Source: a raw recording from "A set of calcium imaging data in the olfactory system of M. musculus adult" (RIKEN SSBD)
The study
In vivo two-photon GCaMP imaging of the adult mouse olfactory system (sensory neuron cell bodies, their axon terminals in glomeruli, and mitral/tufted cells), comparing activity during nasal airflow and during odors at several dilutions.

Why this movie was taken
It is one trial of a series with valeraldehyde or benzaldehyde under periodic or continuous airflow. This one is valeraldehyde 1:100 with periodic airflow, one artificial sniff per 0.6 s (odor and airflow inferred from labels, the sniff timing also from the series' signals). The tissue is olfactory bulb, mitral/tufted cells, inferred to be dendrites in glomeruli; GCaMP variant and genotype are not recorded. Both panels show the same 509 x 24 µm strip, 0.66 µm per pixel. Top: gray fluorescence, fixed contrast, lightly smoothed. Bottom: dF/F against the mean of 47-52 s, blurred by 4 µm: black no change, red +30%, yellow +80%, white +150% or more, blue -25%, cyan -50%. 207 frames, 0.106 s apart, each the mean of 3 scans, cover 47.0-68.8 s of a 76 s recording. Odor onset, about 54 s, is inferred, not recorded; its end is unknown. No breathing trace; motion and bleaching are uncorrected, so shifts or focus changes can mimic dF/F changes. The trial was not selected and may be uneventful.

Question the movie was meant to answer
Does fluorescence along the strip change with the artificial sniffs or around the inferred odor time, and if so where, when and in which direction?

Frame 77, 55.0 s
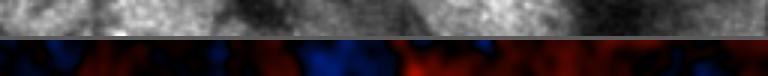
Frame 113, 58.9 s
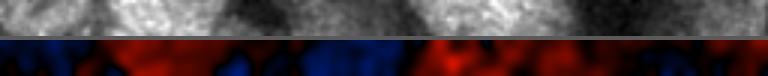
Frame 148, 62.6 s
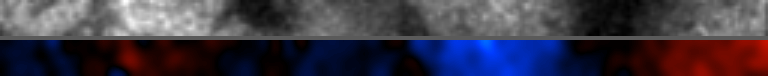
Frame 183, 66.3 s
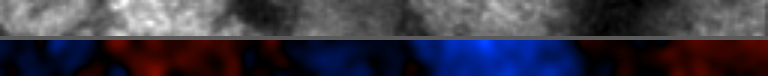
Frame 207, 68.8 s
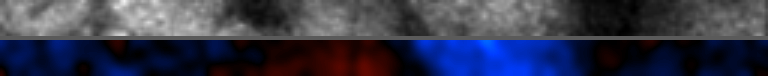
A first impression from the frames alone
The excited glomerulus flips into suppression that outlasts the probable odor by at least 8 s. Seen: after repeated bursts, this glomerulus misses its rise near 60.3 s, sinks to about -22% by 61.1 s and has eased only to about -13 to -20% by 68.8 s. The kymograph shows a sharp onset and very slow recovery. The summary reports the same directions in other valeraldehyde trials. Known: GCaMP decay and spike afterhyperpolarisation are usually much shorter. Inference: tonic firing may stay low because adapted sensory neurons release less glutamate, or because periglomerular inhibition persists. A lasting local focus change is the main alternative.

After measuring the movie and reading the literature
Odor-excited glomerulus stays dim after odor ends
In all six recordings of one strip of mouse olfactory bulb, a unit excited by an odor falls below its resting level when the odor apparently stops and stays low for at least 8 seconds, and after one of the two odors it also follows each artificial sniff at a different moment than before.

First, the tests that could not be run: no blank trial, logged valve or reference dye exists here, so odor offset is inferred and a haemodynamic or pH share is not excluded. All counts come from one strip and one glomerulus.

That glomerulus is excited by odor and then falls below its resting fluorescence in 6 of 6 movies: four with valeraldehyde (-34 to -42% at 61-63 s), two with benzaldehyde (-16 and -19%). In the main movie the last value above baseline is at 60.23 s and the mean is still -26.5% at 67-69 s. The movie's own colour scale gives a milder -24% and -16%, since the gray panel may be clipped at black. Pre-odor averages never stray beyond about 4%. The first observation therefore holds.

Display averaging, blur and the baseline choice can change the size of the drop but could hardly make it: it is sharp in time, confined by the glomerular border, present in 64 of 64 blocks, and absent in the neighbours. Fine texture and contrast are kept and the adjacent dark gap does not dim, so a focus change is unlikely. The excerpt ends at 68.8 s, so full recovery is unseen.

'Flips' is too strong. Troughs between bursts already sink to about -16% during the odor while the bursts shrink. Adaptation or inhibition may build under the excitation and be exposed at offset; mechanism is untested. Nor is this a rule: the left glomerulus is excited and never undershoots.

The tools added one thing. The dim glomerulus still follows the artificial sniffs, with its peak moved by 248 and 244 ms of 600 ms in 2 of 2 periodic valeraldehyde movies. The modulation follows the glomerulus's own fine texture, as local rather than diffuse light should, and sniff-locked motion is below 0.05 um. I first tied this to loss of tonic activity; the counts speak against that. With benzaldehyde the dim target shifts only 42 and 93 ms, while the far-left and the still bright left glomeruli shift 253-278 ms, at low amplitude. In all, 3 of 5 excited glomerulus-odor pairs shift strongly and pairs that were not excited shift 10-60 ms. Cause unknown.

Nearest in print is PMC13066794, opened: odor-excited glomeruli are suppressed after offset, for seconds or more. The drop is thus a clear new case of a known kind. That paper does not treat sniff timing in the words I searched, so the phase change is what is left as possibly new. The likely source paper, on phase coding, could not be read and may contain it.

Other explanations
1. Lasting local focus change (about 4%). Against: same fine structure and contrast, neighbours stable or opposite, 6 of 6 movies. For: no reference dye; fine structure is less well kept in the continuous-flow movies (r = 0.75).
2. Bleaching (under 1%): sudden onset and partial recovery speak against it.
3. Haemodynamic or pH effect (about 8% as main cause): glomerular sharpness speaks against it, seconds-scale recovery for it; not tested.
4. If neural: reduced sensory glutamate (about 35%), glomerular, lateral or feedback inhibition (about 35%), intrinsic afterhyperpolarisation (about 20%), other (10%). Not separable here.
5. For the phase change, diffuse light from neighbours: tested. After odor the modulation follows the target's own fine texture (r = 0.59 and 0.70, other frequencies -0.11 to 0.23), with texture slope equal to whole-target amplitude (0.083 vs 0.088; 0.094 vs 0.083), as local signal should. Against this reading: before odor the texture test is weak in movie 15 (r = 0.47, others up to 0.40).
6. Sniff-locked motion: at most 0.045 um before and 0.03 um after. It exists and its y part is larger before odor in both valeraldehyde movies, so a small contribution to the pre-odor waveform cannot be excluded; a motion of 0.05 um is unlikely to make a uniform 6% modulation.

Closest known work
PMC13066794 (opened, passages; iScience 2026): nearest. Two-photon GCaMP6f of mitral/tufted dendrites in glomeruli of awake mice, 5 s odors. Odor-excited glomeruli are suppressed after offset and odor-suppressed ones rebound; inverted OFF responses last several seconds or longer. Same: structure, sign, duration. Differs: odors, natural breathing, population analysis. A word search for sniff, breathing and inhalation matched only a reference title, so what is left as new is the sniff-locked behaviour after odor under artificial sniffing.
PMC8059884 (opened, passages): glutamate and calcium in mitral/tufted dendrites; suppression often accompanies glutamate below baseline, supporting reduced drive as one mechanism.
PMC6397952 (opened, passages): concentration-change responses; nothing on post-odor suppression in the words searched.
PMC4585128, PMC8474650 (abstract openings only): peripheral versus bulbar adaptation.
Patterson et al. 2013 'odor afterimage' (PMC3761593): citation only, not in the open collection.

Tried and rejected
Rejected: lateral drift, splices, saturation, bleaching; need for sniff pulses (drop also in 2 of 2 continuous-flow movies); specificity to valeraldehyde (target drops in 2 of 2 benzaldehyde movies; far-left goes from about +40% to -11 to -18% after benzaldehyde). Rejected: that every excited glomerulus undershoots (left does not, 6 of 6). Rejected after the new test: my earlier link between the phase change and suppression or loss of tonic activity, because the left glomerulus changes phase by 263 and 278 ms while bright. Rejected: a common calcium floor (0.30-0.31 in periodic valeraldehyde, 0.19-0.20 in benzaldehyde; display scaling between movies unknown). Diffuse light and motion tested for the phase change; texture test weaker in benzaldehyde movie 12 (r = 0.27). Two last searches on phase mechanisms were refused at the limit, so the literature on sniff phase is only partly searched.

